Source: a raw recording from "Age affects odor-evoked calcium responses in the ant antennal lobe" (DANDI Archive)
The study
The authors image the antennal lobe of living clonal raider ants (Ooceraea biroi) of about two weeks (nurse-like) or two months (forager-like) to ask whether odour coding differs with age. Ants received five general odorants, two alarm pheromones or paraffin oil solvent; odours were at 3% or 48%.

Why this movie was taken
It is one recording of many in that comparison, not picked for its content. A 61-day-old worker receives 3% 4-methyl-3-heptanone (alarm pheromone), triggered from 2.4 to 7.4 s. GCaMP6s in Orco-positive olfactory sensory neurons reports calcium in their axons in the glomeruli (two-photon). Right lobe; up is lateral, right is anterior, though the picture may be rotated or mirrored. Top row: mean of 4 planes, 25-70 µm deep; bottom: 4 planes, 85-130 µm. Left: fluorescence; right: dF/F against the first 3 volumes (dark grey no change, brighter a rise, black a fall). 40 volumes, 1.21 s apart, 0-47.18 s; 0.385 µm per pixel. Only 8 of 33 planes are used, so some glomeruli are missed. Planes were aligned in x and y only; depth shifts can cause flicker or bright and dark mottling, and bleaching is uncorrected.

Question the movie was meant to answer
Does calcium in the lobe change around the odour delivery, and if so where, when and for how long?

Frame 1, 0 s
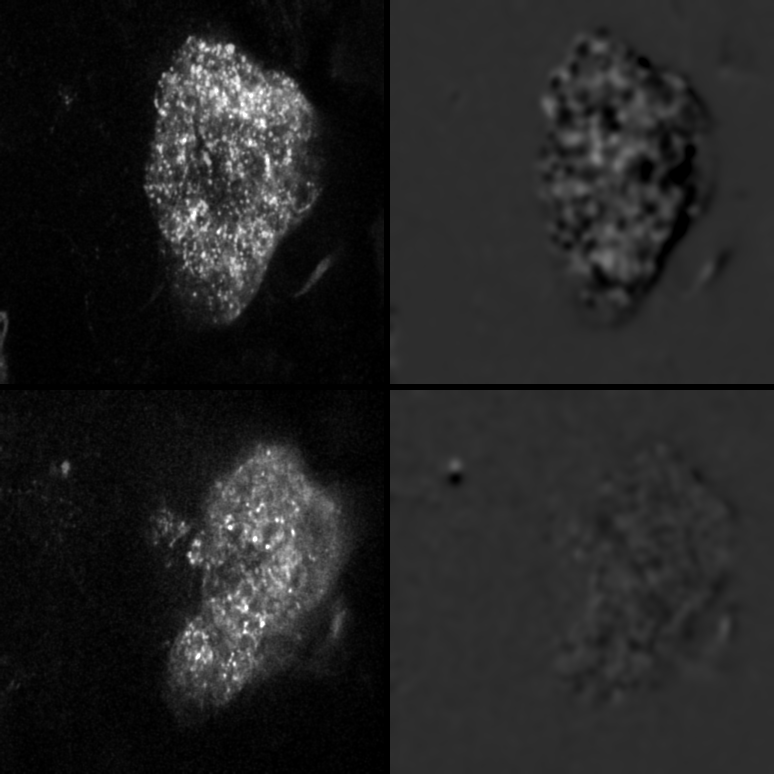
The antennal lobe is this ant's first olfactory relay, and here it is seen through the axons of its sensory neurons. Each olfactory neuron in the antenna typically expresses one odorant receptor together with the co-receptor Orco, which form an odour-gated cation channel. Binding depolarises the neuron, spikes reach its terminals, and calcium enters there to drive transmitter release onto projection neurons and local interneurons. Axons sharing a receptor generally converge on one glomerulus, so odour identity becomes a spatial pattern. Clonal raider ants have roughly 500 glomeruli, and earlier work found that alarm pheromones activate only a few. The test is whether 3% 4-methyl-3-heptanone does so in this old, forager-like worker.

The lobe is now at rest, before odour. Resting GCaMP6s already outlines the axon-filled neuropil at both depths; the bright puncta are probably swollen terminals or accumulated reporter, and neither proves activity. The deeper axons sit close to baseline. The superficial lobe shows fine light-and-dark mottling with a dark rim along one edge, which fits tissue shifting among the baseline volumes better than calcium, since no glomerulus-sized region rises as a unit. A real response must stand out above that mottling.

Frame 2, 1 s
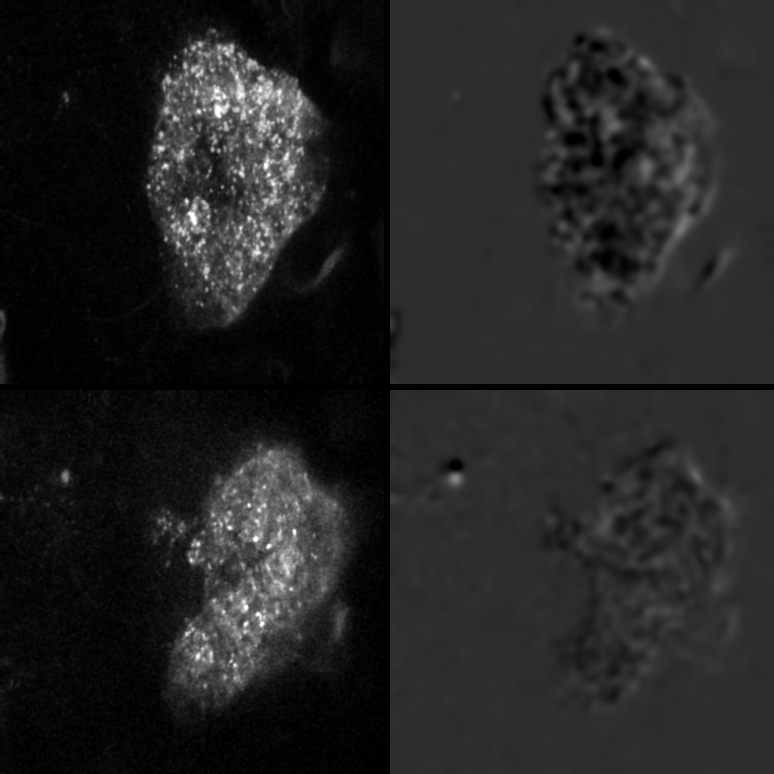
The sensory axons are still waiting for odour, and what has changed is most likely the brain's position rather than axonal calcium. The rim of the superficial lobe that read as a fall a second ago now reads as a slight rise, and much of the interior has swung the other way. A strip of tissue beside the lobe and an isolated spot outside the deep neuropil also swap their paired rise and fall, as displaced objects would. In the superficial fluorescence, a dim, axon-poor patch has opened in the middle of the lobe and the outline has altered, so a slightly different depth is probably being sampled. In a living ant, muscle contractions, gut movement or haemolymph pumping could shift the brain this way, though none is visible here.

No glomerulus-sized region brightens as a unit at either depth. The deeper axons are mottled more weakly, so a modest response would be easier to trust there.

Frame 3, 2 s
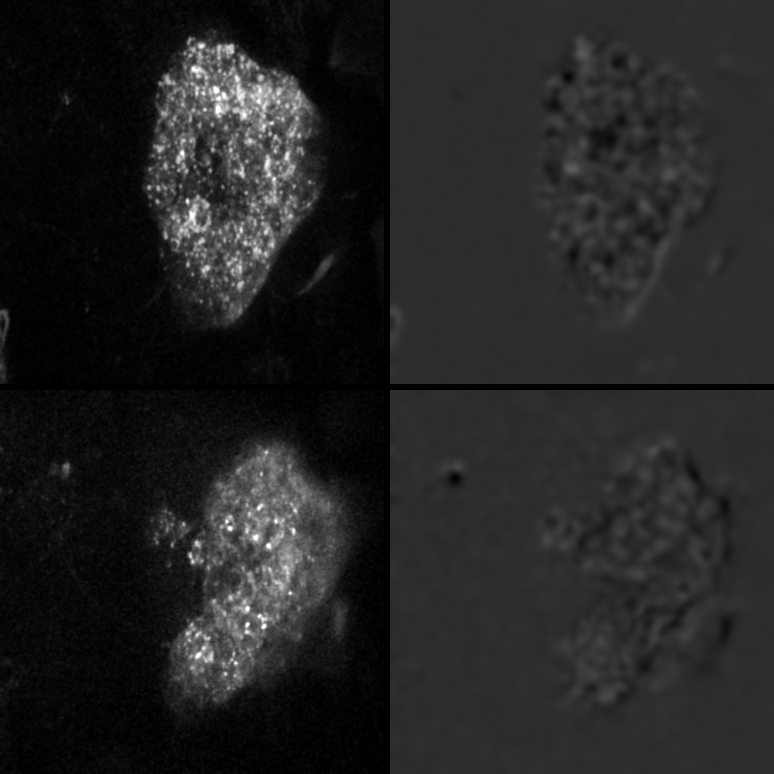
The sensory axons show no odour response yet, although this volume falls at about the moment the delivery is triggered. Odour still has to travel to the antenna and diffuse through the sensillum pores before receptors open and spikes reach the lobe, so silence here is expected.

The brain has probably settled partway back. The superficial mottling is much weaker and finer than a second ago, yet the axon-poor patch in the middle of the lobe remains, so the tissue has not fully returned to its starting depth. A thin line of apparent rise along one superficial margin and a fall along the deep lobe's edge, which rose slightly before, again follow tissue borders rather than glomeruli. The isolated spot outside the deep neuropil has changed too, as a displaced object would.

This is the last volume in the baseline, so movement across these three volumes is built into the reference and may leave fixed patches in later dF/F. Calcium should instead rise after this point in a compact, glomerulus-sized region.

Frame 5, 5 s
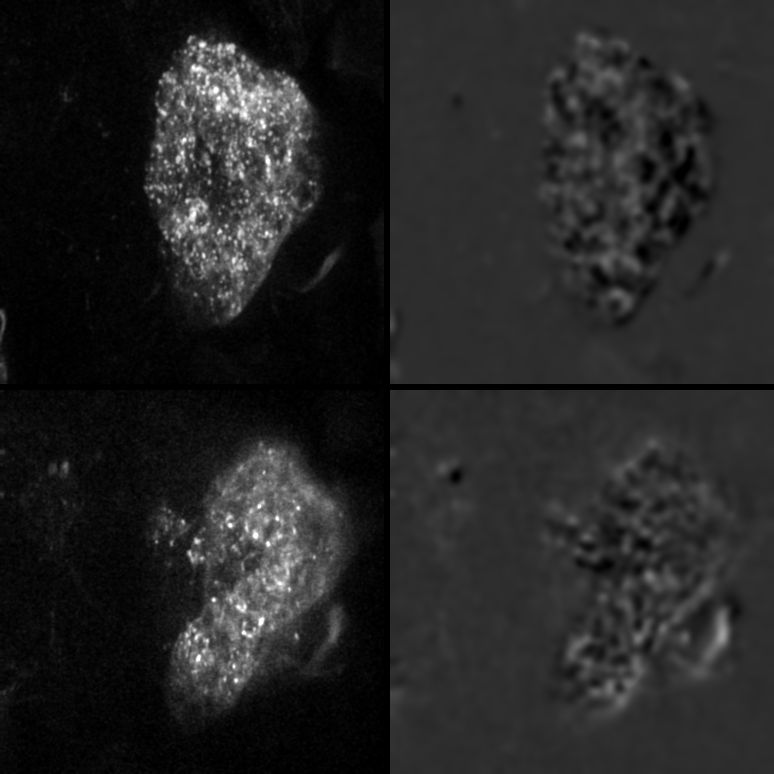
The brain has moved again during odour delivery, and no sensory axon response can be separated from that movement. About 1-2 s after the trigger the deep neuropil breaks into fine paired rises and falls, with a brief bright rim at one end that fades a volume later, while the superficial lobe stays fairly calm. The superficial lobe then mottles strongly too, with falls concentrated along its anterior side. That is much the picture seen at 0 s, so the superficial lobe has probably come back to where it began. The displaced volume at 1 s is part of the reference, so these falls need not mean any loss of calcium. The curved strip beside the deep lobe sharpens and stays bright. It lies outside the glomeruli, so it has probably shifted into these planes rather than gained calcium.

Alarm pheromone could make an ant struggle, but similar shifts preceded the odour, so a link is only a guess. One small ring-shaped rise at the narrow end of the superficial lobe is the nearest thing to a glomerulus; it must persist to count.

The deep planes are now mottled too, so my earlier trust in them was premature.

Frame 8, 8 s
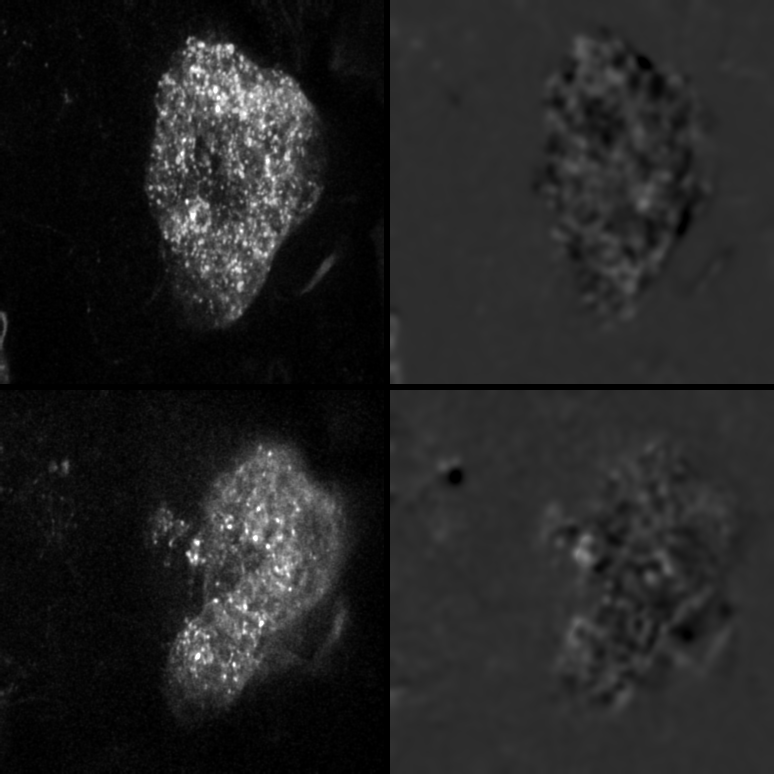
The sensory axons now offer one candidate response. At the posterior margin of the deep lobe, where a small cluster of puncta adjoins the main neuropil, a compact rise appears at 6 s, between about 2.4 and 3.6 s after the trigger. It reaches about a quarter above its resting level by 8 s, just after the trigger ends. Calcium entering the terminals of one receptor type could do this, with GCaMP6s outlasting the spikes. The spot lies on naturally bright puncta with falls beside them, so a small shift could mimic it. Yet the surrounding tissue looks much the same at 4 and 8 s while the spot gains more than comparable patches elsewhere, so calcium is somewhat the likelier reading.

The brain is still moving: the strip beside the deep lobe has faded, a dark lateral rim came and went, and the isolated spot outside nearly lost its fall before regaining it.

Superficially, mottling has weakened. One interior patch brightens by roughly a tenth, about as much as movement produces elsewhere. The ring-shaped rise at the narrow end did not last, so it was probably movement. If the posterior spot is calcium, its course should not depend on where the tissue lies.

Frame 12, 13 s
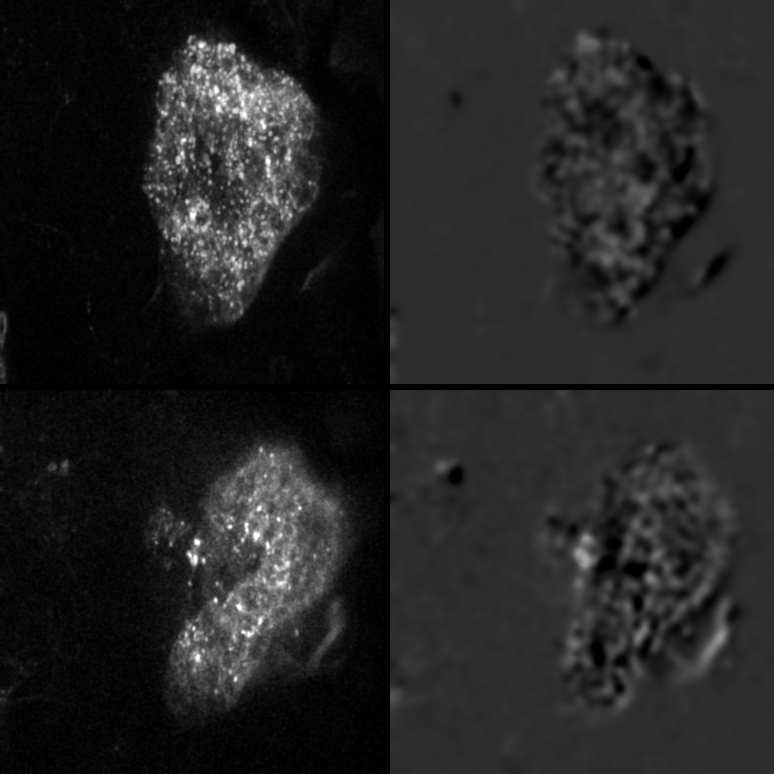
The sensory axons beside the posterior margin of the deep lobe keep their apparent calcium rise for about 6 s after the delivery trigger ends, and it grows slowly from about a quarter above rest to about 40%. The spot stays compact while the mottling around it weakens, changes pattern and then returns, which makes one brief displacement a poor explanation. Lingering pheromone or sustained firing could hold GCaMP6s up in the terminals of one receptor type. A lasting shift that leaves these bright puncta more fully in the sampled planes is the main rival, although volumes at 10-12 s in which the neighbouring tissue closely resembles that before the odour still show the spot raised.

The latest volume is harder to read. The brain moves sharply again: dark patches open next to the spot, the strip beside the deep lobe brightens while its superficial counterpart falls, and mottling strengthens at both depths. The last step in the spot's brightness therefore cannot be assigned to new calcium entry. Smaller deep rises fade or shift between volumes, and no superficial glomerulus clearly joins in.

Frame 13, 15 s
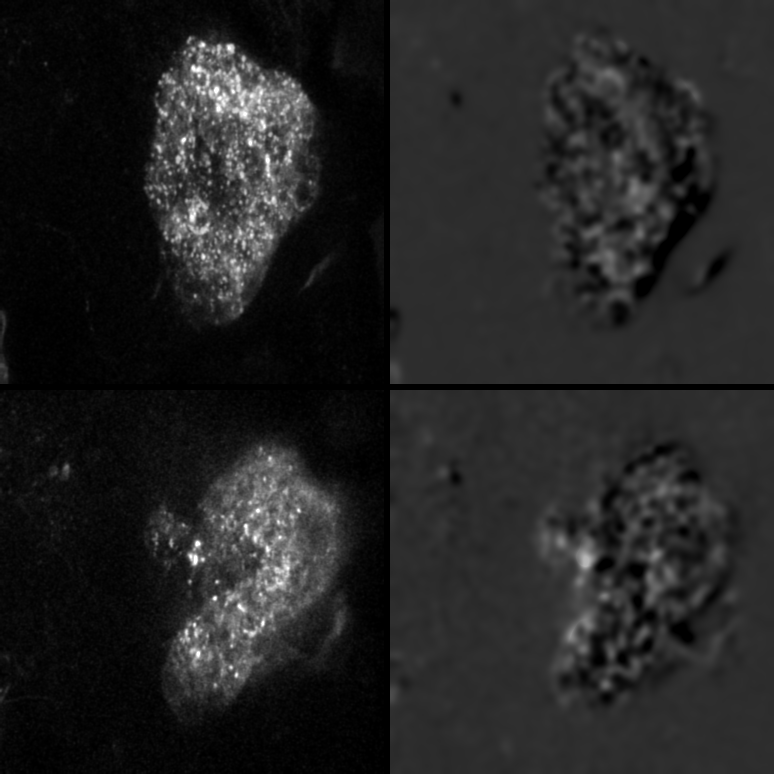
The posterior sensory axons reach their largest apparent calcium rise so far, nearly half above rest, about 7 s after the delivery trigger ended, but the brain has moved again and this volume alone cannot say how much is calcium. In the deep planes the rise is no longer confined to the posterior spot. It runs medially along a thin line of puncta to patches on the posterior margin of the lobe's medial end, as a beaded axon supplying the spot might, and it also includes the small neighbouring cluster. A dark rim opens along the lateral edge. In the superficial lobe, the fall along the anteromedial border widens into a continuous band. Rises on one side with falls on other borders at both depths are what a drifting or tilting lobe would give. The strip beside the deep lobe also fades sharply within one volume, too far from the glomeruli to be odour-driven.

The posterior spot persists, but its lateral part has dimmed and a dark patch still adjoins it. Sustained calcium in one receptor type and displacement therefore both remain possible. A volume in which the lobe returns near its starting position would be a better test.

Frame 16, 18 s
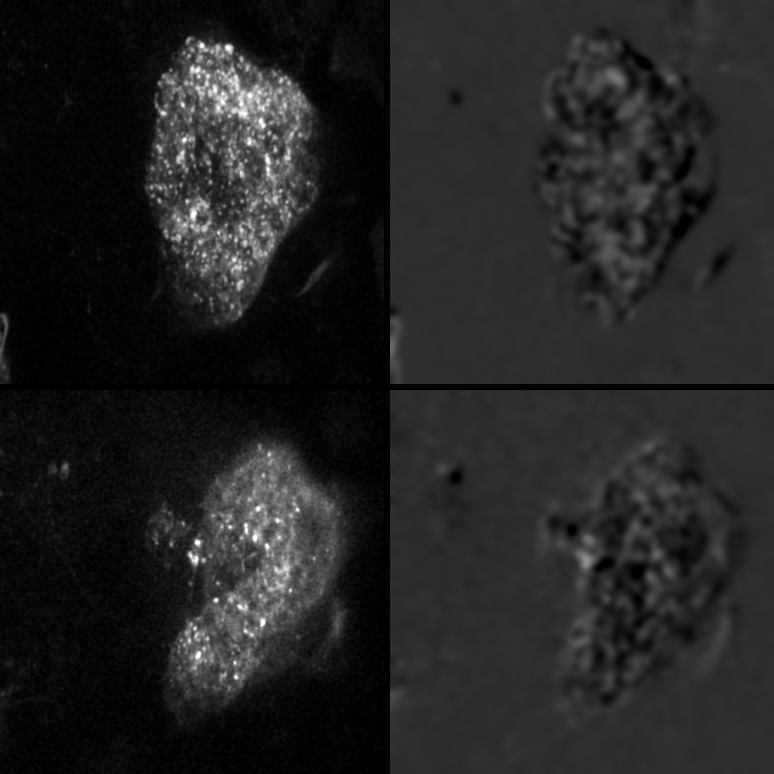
The deep lobe comes back close to its starting position at 17 s, yet the posterior sensory axons stay brighter than before the odour, which favours calcium over displacement. In the deep planes, the rises along the posterior margin of the medial end fade. The dark lateral rim gives way to a faint rise, and the neighbouring cluster of puncta goes from a rise to mostly a fall. The superficial anteromedial band of fall narrows and breaks up over the same seconds.

The posterior spot eases from its 15 s peak but is still about a quarter above rest at 17 s, when the deep mottling is calmest and the lobe most resembles its state at 0 s. If bright puncta had only shifted into these planes, the spot should nearly have vanished there. The dark patch beside it weakens at 17 s and then returns with the mottling, while the spot barely changes, so the two are not simply halves of one displaced structure. Calcium falling slowly in the terminals of one receptor type fits best, though part of the peak may have been movement. Some displacement persists, since the isolated spot outside the neuropil shows a deeper fall. No superficial glomerulus rises as a lasting unit.

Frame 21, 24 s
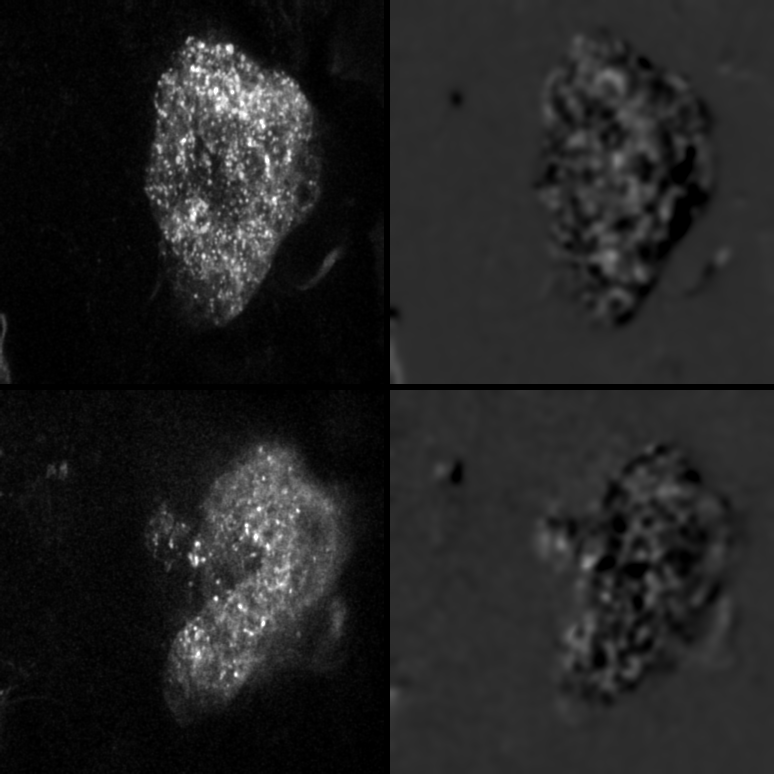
The posterior sensory axons lose their apparent calcium rise slowly, from about a quarter above rest at 19 s to about 17% at 24 s, now 12-17 s after the delivery trigger ended. The decline carries on through repeated tissue shifts, and it is present between 16 and 23 s, when the surrounding tissue looks almost identical. A gradual clearing of calcium, followed slowly by GCaMP6s, would behave this way; the dark patch beside the spot stays throughout.

The lobe's return toward its starting position does not last. The deep lateral rim swings from a faint rise back to a fall within a volume and stays dark. The small posterior cluster goes the other way, from mostly a fall to a rise that lasts to the end of the interval. A rise beginning this late, with falls along the cluster's lateral side, fits displaced puncta better than delayed receptor activation.

The brain probably moves back and forth rather than drifting steadily. The deep strip beside the lobe brightens, fades and brightens again within about 4 s. The superficial strip and anterior lobe margin look much the same at 21 and 24 s, as if the same depth had returned. The superficial anteromedial fall eases at 23 s, then widens again, and no glomerulus rises as a unit.

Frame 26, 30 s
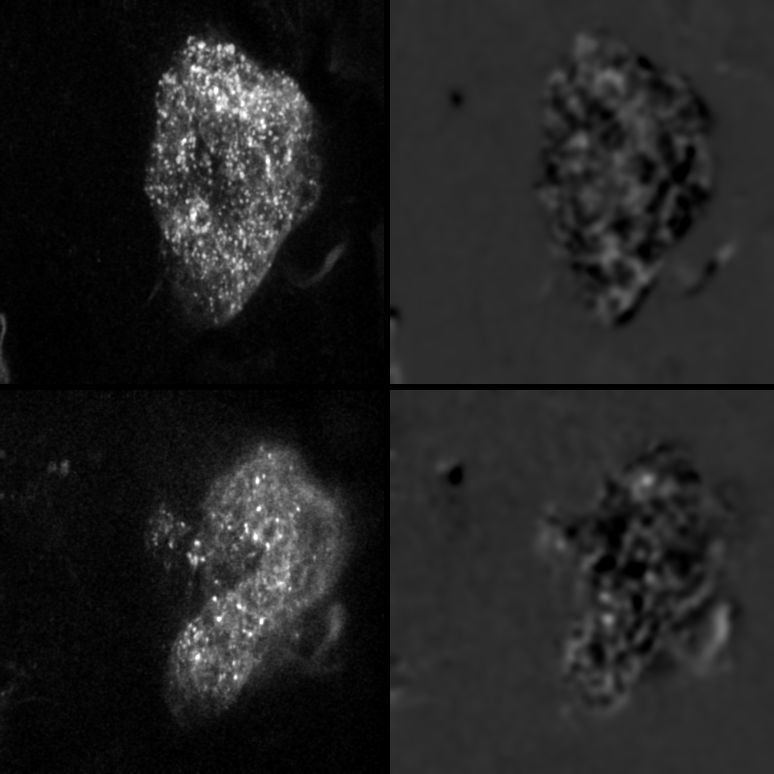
The sensory axons show a new candidate late in the recording, while the older one at the posterior margin completes its decline. In the deep lateral lobe, a compact rise appears about 19 s after the delivery trigger ended and holds through four volumes, some 15-20% above earlier volumes in which the surrounding tissue looks the same. Over the same seconds the strip beside the lobe brightens, disappears and brightens again, so this back-and-forth movement alone does not easily explain the rise. Spontaneous firing in one receptor type could, but so could slower drift bringing bright puncta into these planes, since a few other patches change nearly as much. Its late start makes a direct pheromone response unlikely.

The posterior spot is back within a few per cent of rest at 27 s, about 12 s after its peak, and stays within about a tenth of it through the following shifts. Its fall to rest while the lobe keeps moving is what a calcium transient would do. The dark patch beside it remains without the rise, so that patch probably reflects displaced neuropil rather than a partner of the spot. The neighbouring cluster is weaker at 27 and 30 s.

Superficially, the anteromedial fall narrows, widens and narrows again, and no glomerulus rises as a lasting unit.

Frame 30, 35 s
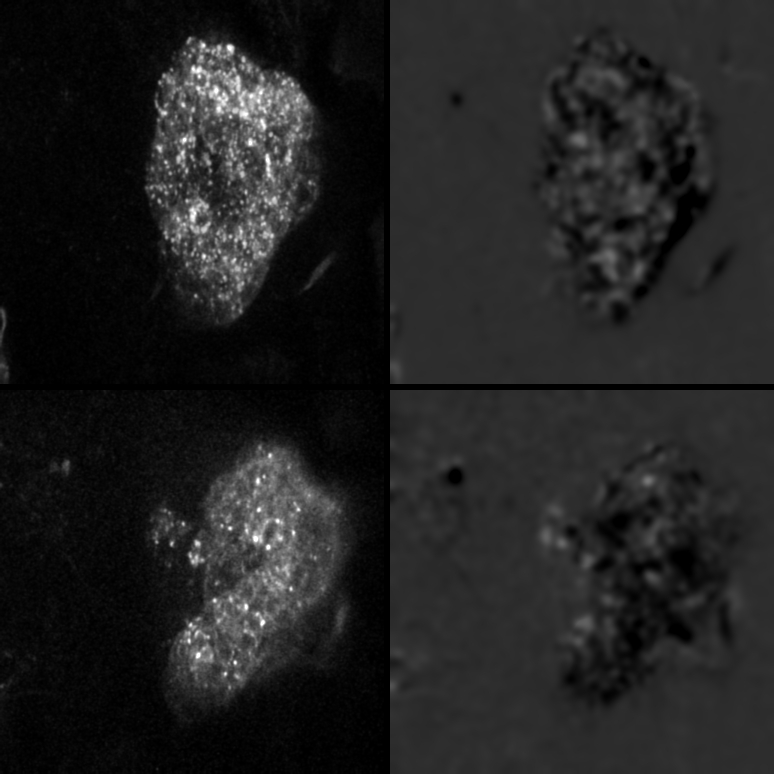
The lateral deep sensory axons hold their late candidate rise until 34 s, so it has now lasted about 9 s, but it shrinks in the last volume, when the tissue moves. Sustained firing in one receptor type is still possible. Because the rise weakens with position, slowly displaced bright puncta now look likelier than I suggested, and it began too late to be a simple response to the pheromone.

The lobe stays near one position at depth until 34 s, then shifts within a volume. The strip beside it turns from a rise to a fall, and the medial end, which carried small rises at 33-34 s, goes broadly dark. Inhibition or calcium loss in the axons would not also dim the strip outside the glomeruli. The posterior spot stays within about 5% of rest through all of this, including the shift, so movement of this kind does not by itself brighten it.

The superficial strip's curved shape returns at 34 s and is lost at 35 s, while the anteromedial fall becomes a continuous band, so the back-and-forth movement continues. No superficial glomerulus rises as a unit.

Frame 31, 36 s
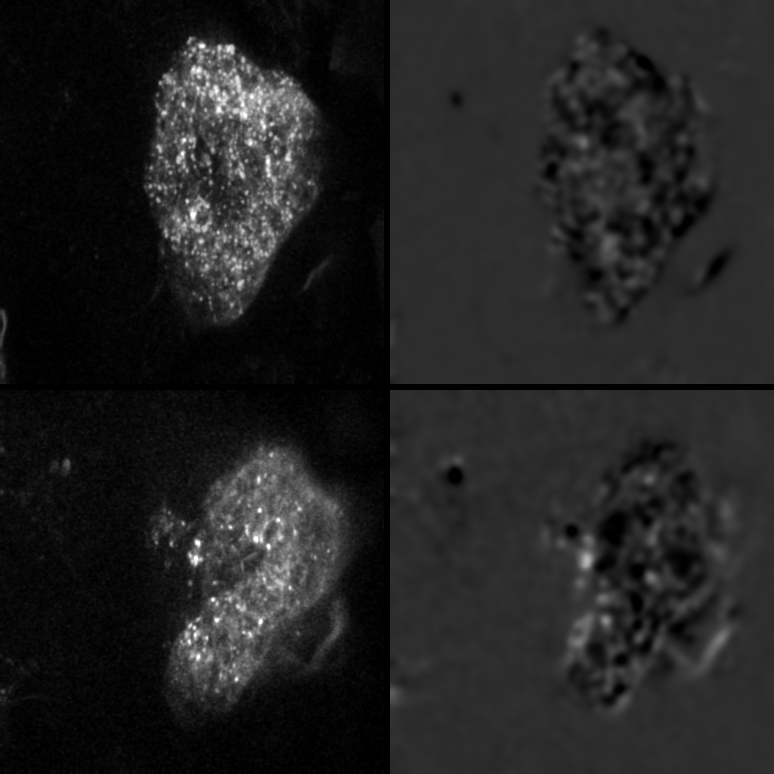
The posterior sensory axons brighten abruptly, by about 30% within one volume, about 29 s after the delivery trigger ended and after some 10 s close to rest. The spot's own puncta brighten where they already lay. Tissue near it looks much as it did at 34-35 s, and against 34 s no comparable deep patch gains more than about 10%. Calcium entry into terminals of one receptor type therefore fits better than displacement. With no odour being delivered, spontaneous firing is the simplest cause, though leftover pheromone cannot be ruled out from this recording.

The lobe does shift as well. In the deep planes, the strip beside it swings back from a fall to a clear rise. The medial end goes from broadly dark to mixed, with a rise along its posterior margin. The neighbouring cluster of puncta loses most of its rise as the spot gains, so the lobe probably tilts or deforms as well as moving back and forth. In the superficial lobe, the continuous anteromedial fall breaks up.

The late lateral candidate weakens further to a faint remnant, making sustained firing there less likely. No superficial glomerulus rises as a unit.

